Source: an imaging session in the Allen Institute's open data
# Inhibition in visual cortex answers a change twice, then holds the picture

When one stationary grating replaced another, the inhibitory neurons in this patch of mouse visual cortex answered in two waves. Cells in layer 2/3 rose at once and peaked within a third of a second. Many cells just beneath the brain's surface did nothing for half a second, then swelled to a peak at a second and a half. After both waves, the population settled into a pattern that identified the grating almost without error for as long as it stayed on the screen.

The mouse made no detectable use of any of this. It was in the first stage of learning to report changes, and it licked no more often after a real change than after none. It sat nearly still and fidgeted every few seconds, and those fidgets drove the deeper cells more than twice as hard as the gratings' changes did. The late superficial cells largely ignored the fidgets. Their strongest sustained activity came in two long bouts of movement, and when the grating finally went away.

## The circuit and the experiment

Inhibitory neurons in the primary visual cortex (V1) are arranged by depth. Layer 1, roughly the top tenth of a millimetre, holds few cell bodies, nearly all inhibitory. They sit among the dendritic tips of pyramidal neurons, the cortex's main excitatory cells. Layer 2/3 holds a different mixture. Parvalbumin cells inhibit pyramidal cell bodies, somatostatin cells inhibit dendrites, and VIP cells mostly inhibit other inhibitory cells.

In this adult male mouse, the calcium indicator jGCaMP8s was targeted to all inhibitory classes, so no cell's class is known. A two-photon microscope followed a column of V1, 400 µm on a side, about 11 times a second for an hour. Seven depths from 32 to 266 µm yielded 492 cells, after merging those seen in two planes. An eighth plane was set aside because its signals jumped artificially every ten seconds. Here "superficial" means the 127 cells at 32 and 74 µm, in or near layer 1. "Deep" means the 222 cells at 190 to 266 µm, probably all in layer 2/3. Response sizes are given in standard deviations (SD) of each cell's own activity over the hour.

The published protocol for this training stage uses full-screen, stationary black and white stripes (Garrett et al., 2020, eLife). One grating gave way to the next with no blank between them, 323 times, after a median of 8.7 seconds. Each change was a quarter turn among four angles: 0°, 90°, 180° and 270°. Gratings half a turn apart share an orientation, and I take them to differ in where the light and dark stripes fall. A lick within a second of a change earned water, and 25 changes came with free water. There was almost no running: forward speed stayed above 5 cm/s for less than 1% of the hour.

## A fast wave below, a slow wave above

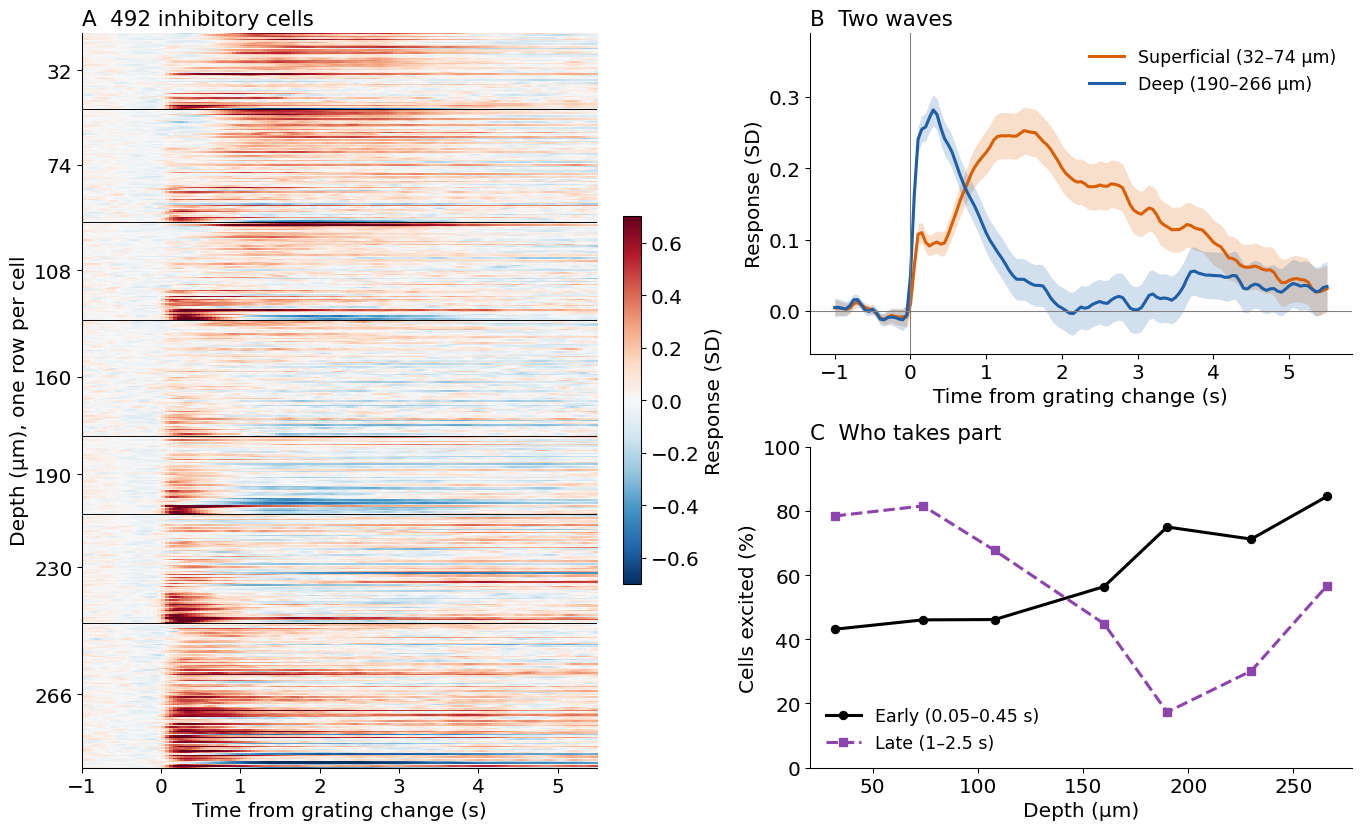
*Responses to the 266 changes that brought no timely lick and no water. Shading in all figures is the standard error across events.*

Deep cells responded within one imaging frame. Their average peaked at 0.3 seconds, at 0.28 SD, and had fallen by half at about 0.9 seconds. In the first half second, 78% of deep cells were excited, against 45% of superficial cells.

The superficial average showed a small early step and then a larger wave, which peaked at 1.5 seconds and stayed above half height until about 3.3 seconds. Between 1 and 2.5 seconds, 80% of superficial cells were excited, against 39% of deep cells. Most strikingly, 58 of the 127 superficial cells joined the late wave with no detectable early excitation, beginning to rise about 0.6 seconds after the change. Only 6 of 222 deep cells behaved this way. I will call the superficial ones "late-only" cells. The shift with depth was gradual, with the typical cell peaking at 1.5 seconds at 32 µm, 1.15 seconds at 108 µm and 0.25 seconds at 190 µm.

A slow indicator can stretch a response, but it does not readily explain half a second of silence. Estimates of firing that remove the calcium decay still put the two peaks at 0.15 and 0.8 seconds. Movement contributed to the late wave but did not create it. On 129 changes with a motionless wheel it measured 0.15 SD, compared with 0.22 overall and zero in equally still periods without a change. Sham changes, when the screen stayed the same, excited no cells. The late wave also hardly depended on the correction for neuropil, the glow from surrounding fibres. The early percentages did, falling to 64% and 24% under a stricter correction and exceeding 90% at both depths with none.

That glow comes from inhibitory fibres, and even around the superficial cells it peaked at 0.15 seconds. Layer 1 therefore probably receives fast inhibition too, perhaps through axons rising from deeper cells, before its own cells add a slower dose.

Other work suggests a mechanism for the delay. In auditory cortex, layer 1 cells expressing the marker NDNF receive strong inhibition from somatostatin cells, and in turn inhibit pyramidal dendrites for seconds (Abs et al., 2018, Neuron). My guess is that the deep burst holds the late-only cells down, and that they rise as it subsides. They might instead inherit their timing from excitation. Brief flashes evoke a second depolarisation in V1 at 0.4 to 2 seconds (Funayama et al., 2015, PLoS Biology), although that study found none with stimuli longer than 200 ms. A brief arousal set off by the change would also fit, because the late wave was erratic. Late-only cells rose by more than 1 SD after one change in eight, and not at all after about a third.

## The picture does not fade

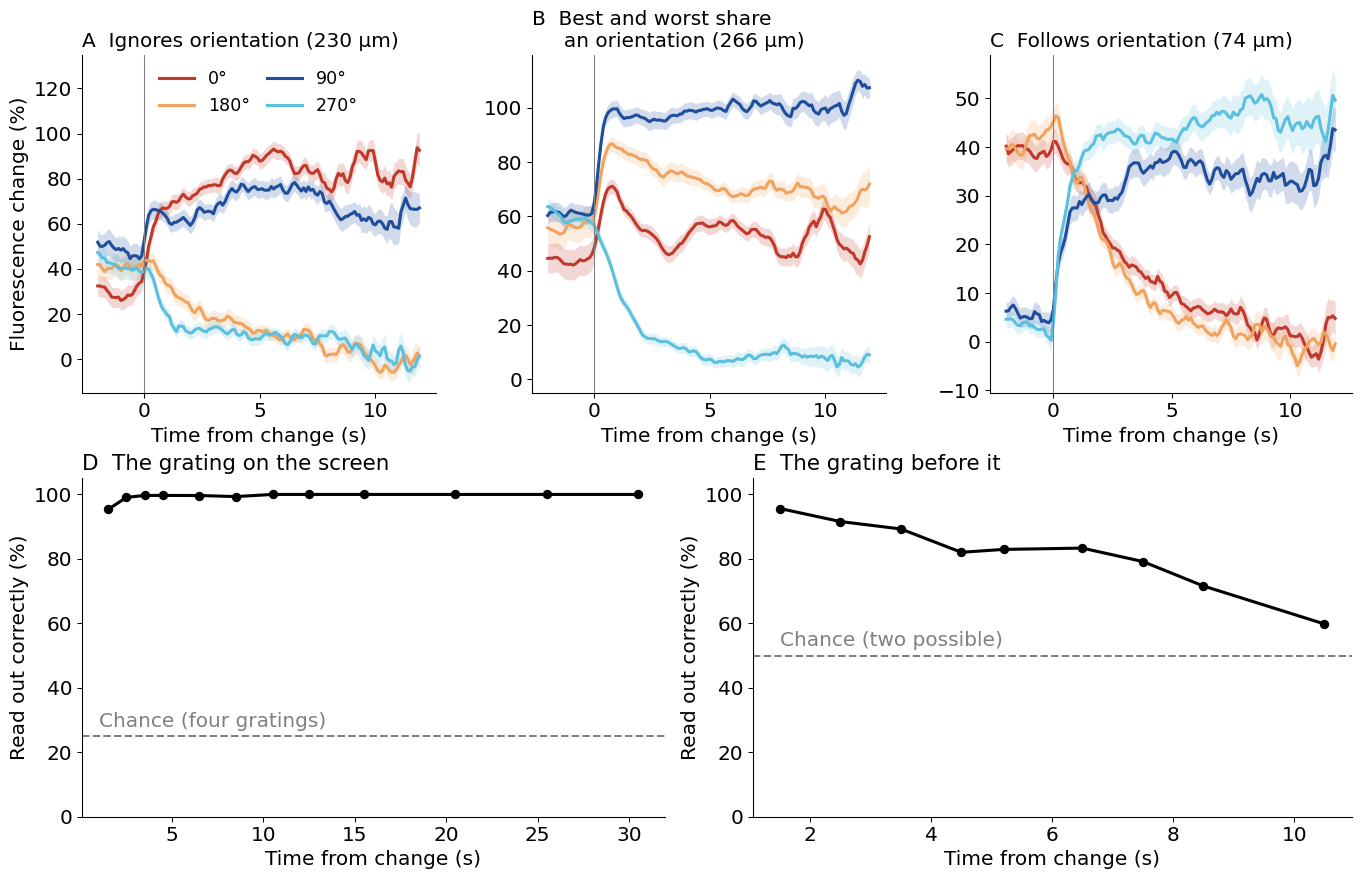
*A–C: three of the most selective cells, with each grating arriving at time zero. Reds share one orientation and blues the other. D, E: how well one second of population activity identifies the present and the previous grating, on trials not used to fit the readout.*

The deep average returns to its starting level within two seconds, which looks like complete adaptation. But that starting level is itself a response to the previous grating. Individual cells step up or down to a new level and stay there.

Three to six seconds after a change, 68% of cells had a level that depended on the grating: 81% of deep cells and 54% of superficial ones. Most were only modestly selective, with the grating explaining a median 9% of their variation from trial to trial. Together they were nearly infallible. The population identified which of the four gratings was present on 322 of 323 trials, and 20 randomly chosen cells managed 80%. The same pattern still identified all 23 gratings that lasted beyond 21 seconds. The mouse moved equally under all four gratings, and identification was perfect on the 65 trials in which the wheel stayed still.

Orientation was only part of what the cells signalled. Two gratings with the same orientation produced patterns about as different as two at right angles. Some cells followed orientation, as in panel C. Others, as in panel B, were most active for one grating and least active for its half-turned twin. The difference between twins grew by about a third from the second to the sixth second. In estimated firing, that growth was a partial recovery from a peak in the first second.

These cells therefore seem to report, continuously, where light and dark lie in their part of the visual field. Small eye movements could keep that input fresh, and eye position was not available here. The slow growth may reflect the gradual strengthening that some V1 interneurons show during prolonged stimulation (Heintz et al., 2022, Nature Communications). Somatostatin cells, which respond strongly to large gratings (Bugeon et al., 2022, Nature), are plausible carriers of the steadiest signals, but that is a guess.

## The stripes leave a slope across the cortex

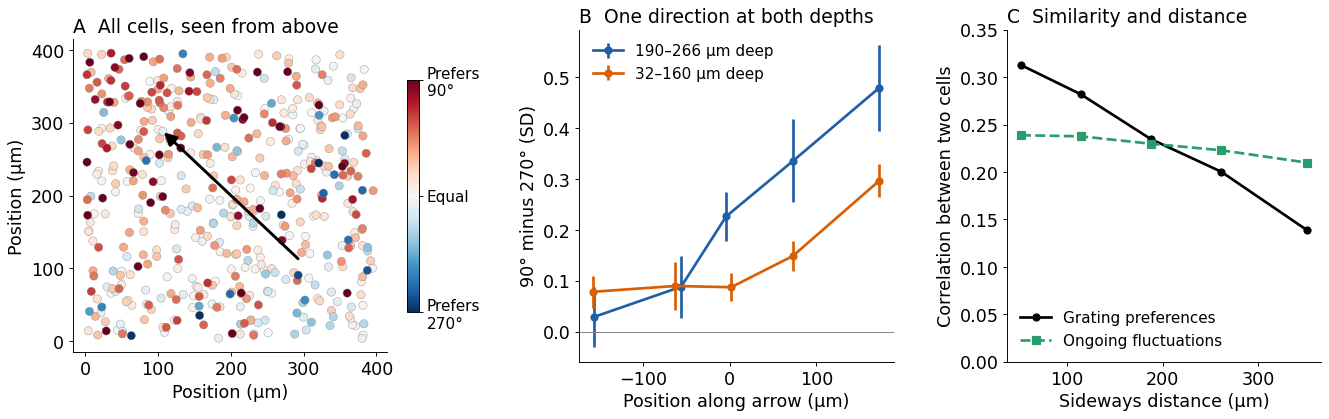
*A, B: each cell's sustained preference between two gratings of the same orientation. C: similarity between cells in different imaging planes.*

If cells care where the stripes fall, neighbours should tend to agree, because they view nearly the same place on the screen. They did. Across the patch, 74% of cells were more active under the 90° grating than under its 270° twin. That share climbed from 59% in one corner to 91% in the opposite corner, about 330 µm away.

The slope ran through the column. Its direction in the deep cells lay within 13° of its direction in the separate cells at 32 to 160 µm, and it survived the stricter neuropil correction. It was nevertheless loose. Position accounted for only 10 to 15% of the differences between cells, and cells with opposite preferences often lay side by side. The other pair, 0° and 180°, showed no significant slope.

Preferences and ongoing fluctuations had different geometries. Among selective cells, the correlation between grating preferences fell from 0.31 for pairs within 75 µm sideways to 0.14 for pairs more than 300 µm apart. Moment-to-moment fluctuations, after removing the average visual response, barely weakened over that distance, from 0.24 to 0.21. They depended more on depth: correlations were 0.29 among superficial cells, 0.27 among deep cells and 0.19 between the two groups.

The likely source of the slope is V1's map of visual space, with this patch viewing only a stripe or two. The bias towards 90° would then be an accident of where the stripes landed. The fluctuations look more like input that spreads widely sideways and treats the layers differently.

## The previous grating leaves a trace, but the hour brings no fatigue

The standing pattern also carried the recent past. Each grating could follow either of two predecessors. About five seconds after a change, the population revealed which one it had been with 83% accuracy, where chance is 50%. Accuracy was 72% at eight to nine seconds. By ten to eleven, with fewer trials left, it was 60% and no longer reliably above chance. The upcoming grating could not be predicted (46%), which argues against slow drift as the explanation.

In the first second or two, lingering calcium can account for this trace. By five seconds it tended to reverse sign in the most selective cells. Of the 99 cells that best distinguished the twins, 68% were now less active if the previous grating had been the one they preferred. The typical effect was small, about 9% of the original preference, and across the whole population the clearest traces went either way about equally often. The reversal resembles a faint negative afterimage, and could arise from adaptation anywhere between the retina and these cells.

Over the hour, nothing wore out. The deep early response measured 0.25, 0.22, 0.26 and 0.31 SD in successive quarters, even as licking bouts dropped from 255 in the first half to 66 in the second. Patterns from the first third of the trials identified every grating in the last third. The superficial late wave appeared to grow, from 0.10 to 0.29 SD. That trend vanished when measured relative to the deep cells, so it may reflect the animal's changing state and is no evidence of learning.

## A fidget outweighs a change of scene

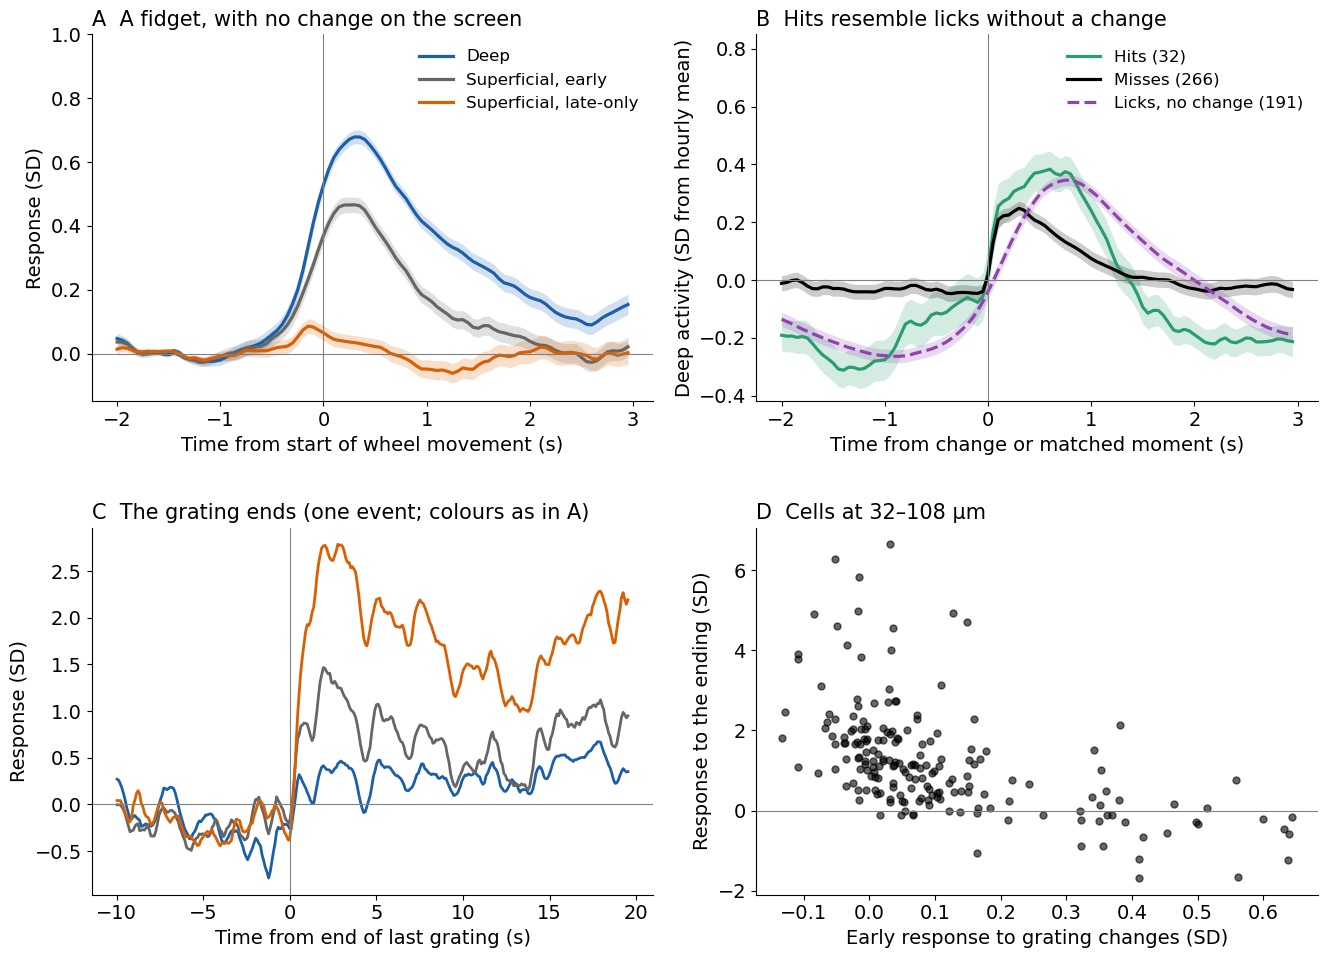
*A: responses to fidgets. B: deep activity around changes with a rewarded lick (hits) or without one (misses), and around licks with no change, placed at the same delays as the hits. C, D: the end of the last grating, discussed in the final finding.*

The mouse often rocked the wheel by a centimetre or two without going anywhere, usually with a lick. In 221 such fidgets well away from any change, 95% of deep cells were excited and 1% suppressed. Their average peaked at 0.69 SD, against 0.28 for a change of the whole screen, and nine in ten responded more to the fidget. Activity began to rise about 0.2 seconds before the wheel moved. The 47 fidgets without licks were about 85% as effective as those with licks.

Across all depths, cells that answered changes early also tended to answer fidgets (rank correlation 0.61). In the first 0.8 seconds of a fidget, superficial cells with an early visual response rose by 0.42 SD. Their late-only neighbours in the same planes averaged 0.01 SD, and no late wave followed. The gap remained without neuropil correction, at 0.68 against 0.24. Movement of the brain under the microscope would hardly sort cells by their visual timing.

The fidget response was partly shaped by the picture. Selective deep cells gave 0.73 SD under their preferred grating and 0.54 under their least preferred. A movement-related input could be amplifying the visual drive. Alternatively, the eyes could be jumping across the stripes, since saccades in head-fixed mice accompany attempted head turns (Zahler et al., 2021, eLife). The missing late wave suggests that a fidget is not simply another change of image. In this mouse, the size of the fast wave alone would be an ambiguous sign that the world had changed.

## The mouse's successes look like coincidences

The mouse licked in time after 32 of 298 changes (11%) and after 6 of 46 sham changes (13%). Even so, deep cells rose further on these "hits" than on misses, 0.43 against 0.26 SD. This could be mistaken for a signature of attention or perception.

Movement is enough to explain it. The wheel moved within a second on every hit, but on only a quarter of misses. Deep cells climbed by 0.75 SD around the first lick of a hit, and by 0.70 around 191 licks made with no change on the screen. Both kinds of lick emerged from a lull, about 0.25 SD below the cells' hourly average. Before a hit, activity had already risen 0.22 SD out of that lull, which only brought it level with misses when the grating changed.

The simplest reading is that the mouse was about to fidget and lick anyway, though a handful of hits may have been real detections. The misses did not come from a lack of visual information in V1. Within 0.6 seconds, the pattern across cells told a missed change from an unchanged screen 98% of the time.

## When the grating ends, the superficial cells surge

After an hour of unbroken stripes, the last grating ended, presumably leaving a blank screen, and imaging continued for 20 seconds. Superficial activity reached half its peak within about half a second and stayed raised to the end. Late-only cells averaged 1.8 SD above the preceding minute, six times their late response to an ordinary change. Their fluorescence went from 13% to 71% above baseline. Early-responding superficial cells rose by 0.7 SD and deep cells by 0.3.

Among the 192 cells in the top three planes, the weaker a cell's early response to changes, the more it rose at the ending (rank correlation −0.64). The start of the session gave no clear mirror image. Late-only cells were 0.9 SD more active before the first grating than in the minute after it appeared, but most of that fall came ten seconds or more later, once the mouse had begun to drink.

One reading is that the grating held these cells down for most of the hour. There are precedents: VIP cells can be suppressed by high-contrast gratings (Millman et al., 2020, eLife), and so can the Sncg class of interneurons (Bugeon et al., 2022). The late wave might then be a brief, partial escape from the same restraint.

Arousal is a serious rival, however, and the ending happened only once. The wheel was nearly still for the first 14 seconds, but a motionless mouse can be startled. Superficial activity was as high in two earlier episodes of sustained movement, with the stripes still on, and the hour's most active periods recruited a similar set of cells (rank correlation 0.55). Release from visual suppression and arousal may both have contributed.

## What this adds up to

In this one mouse, before any measurable skill at the task, inhibitory cells in upper V1 were already divided in time and depth. Deeper cells reacted quickly to both the screen and the body, and held a steady record of the stripes. A large superficial group responded late and sat out brief movements, but surged in two long bouts of movement and when the stripes ended. Whether that group is a single molecular class, and whether learning changes its timing, will take identified cells followed across training.

